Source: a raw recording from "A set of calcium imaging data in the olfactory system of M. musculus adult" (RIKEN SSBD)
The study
In vivo two-photon GCaMP imaging in adult mice at several levels of the olfactory system, comparing activity during nasal airflow (natural breathing, artificial sniffing or continuous flow) and during odors at several dilutions.

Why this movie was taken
It is one of many recordings with benzaldehyde or valeraldehyde under periodic or continuous airflow. This one is labelled benzaldehyde 1:100 with periodic airflow, one artificial sniff per 0.6 s (inferred). It shows olfactory bulb mitral/tufted cells, probably dendrites in glomeruli (inferred); GCaMP variant and mouse line are not recorded. Both panels show the same 509 x 24 µm strip, 0.66 µm per pixel. Top: gray fluorescence, fixed contrast, lightly smoothed. Bottom: dF/F against the mean of 47-52 s, blurred by 4 µm: black no change, red +30%, yellow +80%, white +150% or more, blue -25%, cyan -50%. The 207 frames, 0.106 s apart, each average three scans and cover 47.0-68.8 s of a 76 s recording. Odor times are not recorded; onset near 54 s is inferred from sampled trials of the series. There is no motion or bleaching correction, and detector offset is not subtracted.

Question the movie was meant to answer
Does fluorescence along this strip change during periodic airflow and around the odor period, and if so where, when and in which direction?

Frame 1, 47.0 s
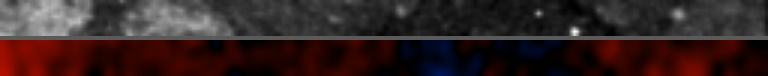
Mitral and tufted cells, the output neurons of the olfactory bulb, probably fill this strip with their GCaMP-labelled dendrites. In the mouse bulb, each principal mitral or tufted cell usually sends its apical tuft into one glomerulus, where axons from sensory neurons sharing one odorant receptor release glutamate. Periglomerular and short-axon cells inhibit within and between glomeruli, so odor can raise or lower calcium. Airflow alone can also drive the circuit, because some sensory neurons respond to mechanical pressure and air carries background odor. The experiment delivers an artificial sniff about every 0.6 s, then benzaldehyde, to ask how the two inputs combine.

Two brightly labelled patches lie at one end, separated by a darker gap, and are probably neighboring glomeruli; dimmer neuropil and a few compact bright spots, perhaps small processes or somata, fill the rest. Resting brightness reflects indicator level as well as calcium, so it does not rank activity.

Before the inferred odor time, calcium is already uneven: the outer bright patch sits about 15% above its own 47–52 s mean, its neighbor and the opposite end are raised by only about 6%, and the middle is near its mean. This could be one phase of a sniff-locked rhythm or a slower drift; a single frame cannot tell.

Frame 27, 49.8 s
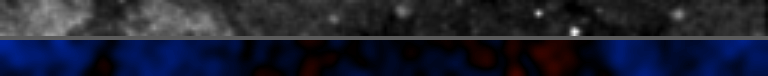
Each artificial sniff briefly excites the glomerular dendrites before the inferred odor time, so the raised state at 47.0 s was one phase of a rhythm. The outer bright patch climbs to about +12–16% at 47.5, 48.2, 48.7 and 49.3 s and sinks to about −15–17% between, one cycle every 0.6 s. That matches the nominal sniff and fits airflow-locked glutamate release, probably from mechanosensitive sensory axons or background odor, with calcium clearing between sniffs. Sniff-paced glomerular activity in clean air is known from other mouse work, partly through mechanosensation (PMC7378796).

The opposite end cycles in step with the outer patch, at about ±9%. The neighboring bright patch follows at only about ±6% and trails by less than 0.1 s, as does a dim rounded patch toward the opposite end; a slightly longer input latency, or slower rise, in these probable glomeruli could account for it.

The dim middle shows no steady sniff rhythm. That regional selectivity, with fixed outlines, argues against a uniform brightness artifact, though small focal movements remain possible.

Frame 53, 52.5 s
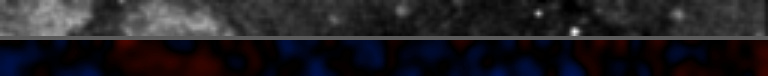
The dendrites keep following the sniffs without a sustained rise, still before the inferred odor time, and the nearer half of the dim middle now joins weakly. The outer bright patch peaks at about +8–14% near 49.9, 50.5, 51.1, 51.7 and 52.3 s, with troughs of about −16 to −21%. The middle neuropil next to the inner patch rises to about +6–8% at 50.1, 50.6 and 51.3 s, roughly at sniff pace and slightly after the outer patch, then returns to its mean. A dim rounded patch toward the opposite end reaches about +9% at 50.7 and 51.2 s.

This fits one airflow pulse reaching different glomeruli with different strength and latency, perhaps shaped by local inhibition. The inner bright patch still trails the outer one by less than 0.1 s, so at 52.5 s it is slightly raised while the outer patch is already falling. Troughs coincide along much of the strip, as at 51.5 s, because all of these areas share the sniff. Compact spots stay in place, which argues against lateral movement, although a small focal component cannot be excluded.

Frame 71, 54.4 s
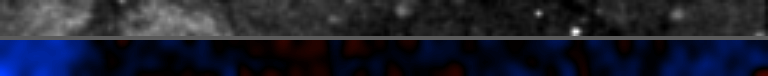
Dendritic calcium in the outer probable glomerulus continues its 0.60 s sniff rhythm unchanged up to the inferred odor time. It peaks at about +11–12% at 52.9, 53.5 and 54.1 s and bottoms near −16 to −19% at 52.7, 53.2 and 53.9 s, already falling again at 54.4 s. Each sniff probably triggers a glutamate burst from sensory axons, and calcium falls within about 0.3 s as input stops and inhibition and extrusion act.

The opposite end cycles in step. The inner glomerulus also follows each sniff, at about half the outer amplitude and less than 0.1 s later; at 52.5 and 53.1 s it is still up as the outer one has begun to fall. A small difference in input latency or rise time explains this without opposed drive. The middle stays close to its mean, with no firm sniff rhythm.

The troughs are no deeper than earlier ones, so nothing here shows odor-evoked inhibition, and no sustained rise has begun. The compact spots stay in place, which argues against large movement.

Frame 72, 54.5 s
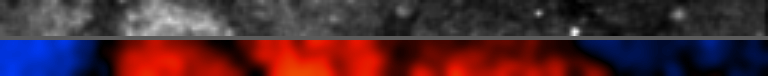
Mitral and tufted dendrites in the inner probable glomerulus and the middle neuropil are suddenly and strongly excited, probably by the first sniff carrying benzaldehyde. Within one 0.1 s frame, calcium climbs from near its mean to about +23% in the inner glomerulus, +28% in the neuropil just beyond it and +15% in the farther middle, well above the earlier airflow fluctuations there. Sensory axons whose receptors bind the odor probably released glutamate almost together, depolarizing the tufts and opening calcium channels. Narrow, less-raised gaps divide the active zone, so the dim middle may hold several glomeruli.

The outer glomerulus lies near −20% and the opposite end remains mildly low, about −5%. Both were due for an airflow trough, so this could be the usual phase or the very start of lateral inhibition; their next expected peak, near 54.7 s, will help separate these.

The compact spots hold position, which argues against lateral movement. An unusually strong airflow response remains possible until the rise repeats or persists.

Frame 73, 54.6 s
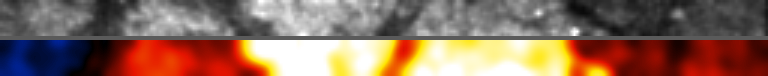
Two probable glomeruli in the formerly dim middle are now massively excited: their mitral and tufted dendrites climb from about +15–30% to +130–140%, locally +150% or more, within one 0.1 s frame. This far exceeds any earlier airflow response here, so benzaldehyde carried by the sniff is now the likeliest cause, although the odor time remains inferred. Synchronous glutamate release from sensory axons probably drives spiking and calcium entry throughout the tufts, perhaps amplified by glutamate spillover and electrical coupling among sister cells.

Each active territory is about 100 µm wide, glomerulus-sized, and a narrow, less-raised gap divides them, supporting my suggestion that the middle holds several glomeruli. The inner bright glomerulus began rising with them but gains little more, reaching about +30%, so its input is probably weaker or quickly limited by inhibition. A dim rounded patch between the farther of the pair and the opposite end starts to rise too, to about +18%.

The outer glomerulus recovers only to about −8%, where its earlier rhythm would have carried it to about +8%, while the opposite end reaches +16%, well above its usual airflow rise. A shortfall in one and an excess in the other fit early lateral inhibition of the outer glomerulus plus some odor drive at the opposite end, but one frame is thin evidence and scattered light could add to nearby signals.

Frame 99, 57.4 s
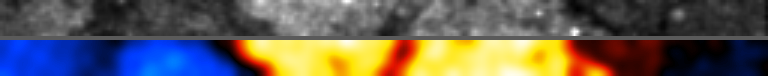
The benzaldehyde response has split into sustained excitation, suppression and one brief burst. Mitral and tufted dendrites in the two middle glomeruli cycle with every sniff for nearly 3 s, from about +55–95% between sniffs to about +140–150%, the limit of the display, at each peak. Each sniff probably renews sensory glutamate release before calcium clears, so a rhythm rides on a raised level.

The dim rounded patch beyond them, probably another glomerulus, peaks at about +35–40% at 54.8 s and then drops to weak sniff-paced rises of about +7–15%. Because its bright neighbor peaks just as high on later sniffs, scattered light cannot explain the burst; fast inhibition or receptor adaptation probably cuts it short.

The inner glomerulus reverses: calcium falls from about +28% through baseline at 55.6–56.0 s to −26% by 57.4 s. Its earlier airflow rhythm was only about ±6%, so most of this loss must be tonic activity. Interneurons recruited by its active neighbors probably silence it; hyperpolarization after its own burst is an alternative.

The outer glomerulus is suppressed from the first odor sniff. Its peaks reach only −8 to −15% instead of about +12%, and its troughs deepen to about −27 to −32% from −17%, so the whole cycle sinks and its swing shrinks by about 40%, as expected if inhibition removes both steady and sniff-driven activity. Fixed outlines, and an opposite end still cycling with slightly larger peaks, argue against a focal shift or uniform bleaching.

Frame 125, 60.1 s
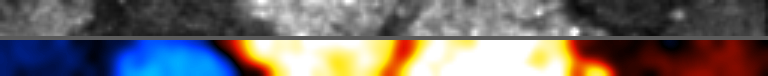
Benzaldehyde keeps driving the two middle glomeruli nearly 6 s after their response began. Calcium in their mitral and tufted dendrites falls to about +50–60% in the nearer glomerulus and +75–80% in the farther one between sniffs, then returns to +130–145% with each sniff. The nearer one weakens slightly: its peak rise in raw fluorescence is about a quarter smaller than in the first odor sniffs, against under a tenth in the farther one, a difference the dF/F display hides near its upper limit. Mild sensory adaptation, transmitter depletion or growing inhibition in that glomerulus could explain it.

The outer glomerulus cycles in step with them but entirely below baseline, from about −25 to −29% in troughs to about −8 to −12% at peaks. Its troughs lie roughly 10% deeper and its peaks about 20% lower than before odor. Inhibition, perhaps including presynaptic inhibition of sensory axons, probably lowers its steady activity and trims each sniff-driven burst without abolishing it.

The inner glomerulus sinks slowly to about −35%, near −40% at its core, with little rhythm, fitting a stronger, sustained loss of ongoing activity. Because it lies between rhythmic neighbors, scattered light or whole-field flicker cannot easily explain their cycling. The opposite end reaches only about +12–15%, close to its ordinary airflow response.

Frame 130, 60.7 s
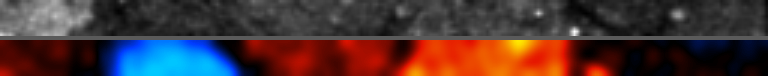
Benzaldehyde drive to the two middle glomeruli is probably ending, about 6 s after their response began. Mitral and tufted dendrites make a last full peak of about +130–140% at 60.2 s, then their calcium falls smoothly to about +17% in the glomerulus nearer the inner one and +43% in the other by 60.7 s, below their earlier between-sniff dips. Sensory glutamate release has probably stopped or dropped sharply while pumps and buffers clear calcium, at a rate the indicator may limit.

Airflow apparently continues: the outer glomerulus falls to about −25% at 60.4 s, then climbs to +8% by 60.7 s, its first rise above baseline since odor began. It now rises while the middle pair still falls, breaking their shared rhythm. A sniff carrying little odor would do this, and the outer peak recovering within a single cycle suggests that its inhibition lifts almost as soon as the odor drive stops.

The inner glomerulus stays near −39%, so its suppression outlasts its neighbors' peak excitation, through slow inhibition or its own hyperpolarization. The next sniff must confirm that odor has gone.

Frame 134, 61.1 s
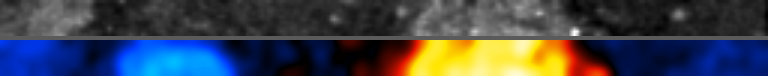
Benzaldehyde drive has ended unevenly: the two middle glomeruli, paired throughout the response, now part company. Mitral and tufted dendrites in the one nearer the inner glomerulus keep losing calcium, from about +7% to baseline by 61.0 s. The farther one bottoms at about +40% at 60.8 s, then climbs to roughly +90% by 61.1 s, so its calcium entry has clearly resumed.

Residual odor could do this, if this glomerulus's receptor is more sensitive; a rebound, an odor-off response or self-sustained depolarization are alternatives that nothing here excludes. It starts rising just as the outer glomerulus falls from +9% to about −17%, although they cycled in step during odor. Work in awake mice suggests that a steeper rise of odor moves responses earlier in the sniff (PMC6325545), so dilute vapor could produce this lag.

The opposite end also dips, to about −11%, as expected for an airflow trough. The inner glomerulus stays near −33 to −37%, so its suppression persists after one strong neighbor has fallen quiet.

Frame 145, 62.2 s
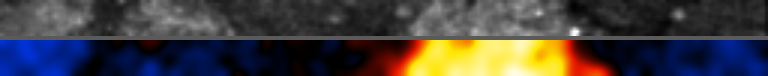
The inner glomerulus is escaping its suppression in sniff-sized steps. Calcium in its mitral and tufted dendrites stays near −36 to −38% until 61.4 s, rises to −20% at 61.6 s, sinks to −31%, then jumps to −5% at 62.2 s. The abrupt, growing rises suggest that airflow-driven glutamate bursts are getting through again as inhibition wanes.

Their timing has changed. Before odor the inner glomerulus trailed the outer one by less than 0.1 s; now it peaks when the outer glomerulus and opposite end are low, roughly half a sniff late. A fixed input latency cannot produce such a shift. Inhibition that blocks the early part of each sniff and releases the cells afterwards could, as could a different set of cells dominating the signal.

The farther middle glomerulus holds about +80–100%, with a small sniff-paced ripple that rises and falls with the inner glomerulus, while the nearer one stays at or just below baseline. Recovery beside this continuing activity suggests the farther glomerulus is not enough to sustain the suppression; inhibition linked to the quiet one, or the inner glomerulus's own slow after-effect, could be fading. Lingering odor or an off response could still drive the plateau. Only one strong recovery is visible, so the next trough matters.

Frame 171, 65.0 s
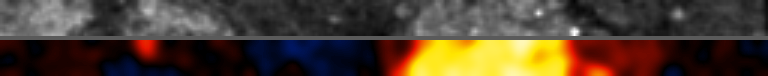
The inner glomerulus has left its suppression, and each sniff now excites it about twice as strongly as before odor. Its mitral and tufted dendrites rebuild over successive sniffs, with peaks of +7% at 62.9 s, +19% at 63.4 s, +26% at 64.0 s and +29% at 64.7 s, and troughs that climb from −23% at 62.6 s to just above baseline by 64.5 s. Peak and trough both rise, as expected if inhibition or an after-hyperpolarization fades; the larger swing suggests a rebound in excitability as well.

Each inner peak comes when the outer glomerulus is low, about 0.36 s after its peak, so the delayed timing that appeared after odor holds steady. One small zone, about 12 µm wide and cut by the strip's edge, rises earlier and higher, to about +55%; its size fits a cell body or thick dendrite with stronger input at the glomerulus's rim.

The farther middle glomerulus stays near +90–100%, with a ripple of only about ±4% in step with the inner glomerulus. Such nearly tonic calcium fits lingering odor, or slow depolarization such as metabotropic glutamate signaling, and evidently does not prevent the inner one's recovery. The nearer middle glomerulus remains near or slightly below baseline.

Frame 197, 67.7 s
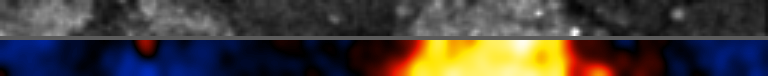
The inner glomerulus is losing its regained sniff response while the outer one keeps cycling and the farther middle one stays tonically active. Inner peaks shrink from about +27% at 65.3 s to +23%, +13%, +3% and −5% at 67.6 s, and troughs slip from about +2% to −9%, so its rhythm fades together with its mean. Its small hot zone weakens too, though it stays above baseline even in troughs. Waning excitability after a rebound, or slowly returning inhibition, could do this. It still peaks about 0.38 s after the outer glomerulus, close to opposition.

The farther middle glomerulus holds about +85–100% with no decline, about 7 s after its second rise, and only a faint sniff ripple of about ±4%. It shone brighter during odor, so indicator saturation does not explain the flatness. Lingering odor should wash out and follow the sniffs more strongly, so slow self-sustained depolarization of its mitral and tufted cells now seems likelier, perhaps through group I metabotropic glutamate receptors, which other work links to prolonged odor responses (PMC5776129); odor held in mucus remains possible.

The outer glomerulus keeps its rhythm, but its peaks slip from about +5% to near zero and its troughs to about −19%, a slow loss of drive, bleaching or slight focal drift.

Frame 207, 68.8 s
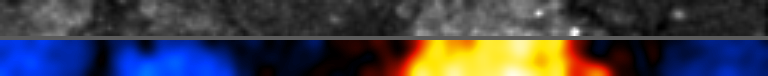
The inner glomerulus loses the last of its rhythm and slips back into suppression while airflow continues. Calcium in its mitral and tufted dendrites goes steadily from about −10% at 67.8 s to −22% by 68.8 s without a clear peak, and its hot zone fades to slightly below baseline. The outer glomerulus meanwhile completes two airflow cycles, near baseline at 67.8 and 68.5 s and about −20% at 68.2–68.3 and 68.8 s, with the opposite end in step, so sniff input has not stopped.

Renewed local inhibition, perhaps recruited by the farther middle glomerulus, could explain the relapse, as could the end of a transient rebound. That neighbor's steady signal argues against bleaching as the main cause, though a slight focal shift remains possible.

The nearer middle glomerulus shows only faint rises, about +6% at 68.1 and 68.6 s. The farther one stays near +80–98%, so one glomerulus holds an aftereffect about 8 s after odor drive apparently ended, and the circuit has not returned to its pre-odor state.

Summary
Mitral and tufted cell dendrites, probably gathered in glomeruli, take glutamate from sensory axons, while local interneurons restrain them. Before odor (47.0–54.4 s), airflow drives calcium in the outer glomerulus (about +12 to −17%) and the opposite end in step, every 0.60 s; the inner glomerulus follows more weakly, less than 0.1 s later.

At 54.5–54.6 s, two dim middle glomeruli jump to about +130–140%, probably as benzaldehyde arrives, and then cycle with each sniff, between about +50–95% and +130–150%, until 60.2 s. A small patch beyond them fires one burst at 54.8 s. The inner glomerulus rises briefly, then sinks to about −39%; the outer one keeps cycling, but entirely below baseline, as expected if inhibition removes ongoing activity.

After 60.2 s both middle glomeruli fall. The nearer one returns to baseline by about 61.0 s; the farther one dips to about +40%, climbs again and holds about +80–100% to the end. The inner glomerulus rebuilds sniff-driven peaks, to +29% at 64.7 s and now about half a cycle behind the outer one, then fades to −22% by 68.8 s.

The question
The movie answers this largely. Periodic airflow moves the outer glomerulus and opposite end up and down (47.5 versus 47.8 s), and the inner one less. The odor period excites two middle glomeruli and suppresses the inner and outer ones (60.1 s). Onset is at 54.5–54.6 s, decline from about 60.2 s, and one aftereffect persists (62.2 and 68.8 s). Fixed outlines, stable compact spots and opposite-signed neighbors argue against bleaching or gross motion.

Linking these times to odor remains inferred, because valve times and a blank trial are missing, but four companion recordings with benzaldehyde or valeraldehyde begin responding at about the same moment. In the two under continuous airflow the regular pre-odor rhythm is absent, so that rhythm belongs to the sniffs. Inhibition is inferred, small focal shifts are not excluded, the display clips the largest peaks, and the uncorrected detector offset makes amplitudes approximate.

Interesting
1. The farther middle glomerulus dips, then holds a plateau for about 8 s with only a ±4% sniff ripple. The plateau also follows benzaldehyde under continuous airflow, where it decays by nearly 40%, but not valeraldehyde, which also excites this glomerulus. It could be slow self-sustained depolarization, perhaps through metabotropic glutamate receptors, or retained odor. I am confident of the plateau, unsure of its cause. Image sensory-axon release alongside the dendrites, measure odor with a photoionization detector, and block mGluR1.

2. The inner glomerulus is suppressed, regains its rhythm, then relapses while airflow continues. Under continuous airflow the same odor excites it first and leaves it about 20% low only afterwards, so airflow or its higher resting signal here may set the sign. I am moderately sure this is biological. Repeat trials with a structural marker, and silence periglomerular or short-axon cells.

3. The inner glomerulus changes its phase: it trails the outer one by about 0.07 s before odor and by about 0.36 s of a 0.60 s sniff during recovery. Early-sniff inhibition or a different set of active cells could cause this; a fixed latency could not. I am confident of the shift within this one trial. Align faster imaging to recorded nasal pressure, vary sniff rate, and block local inhibition.

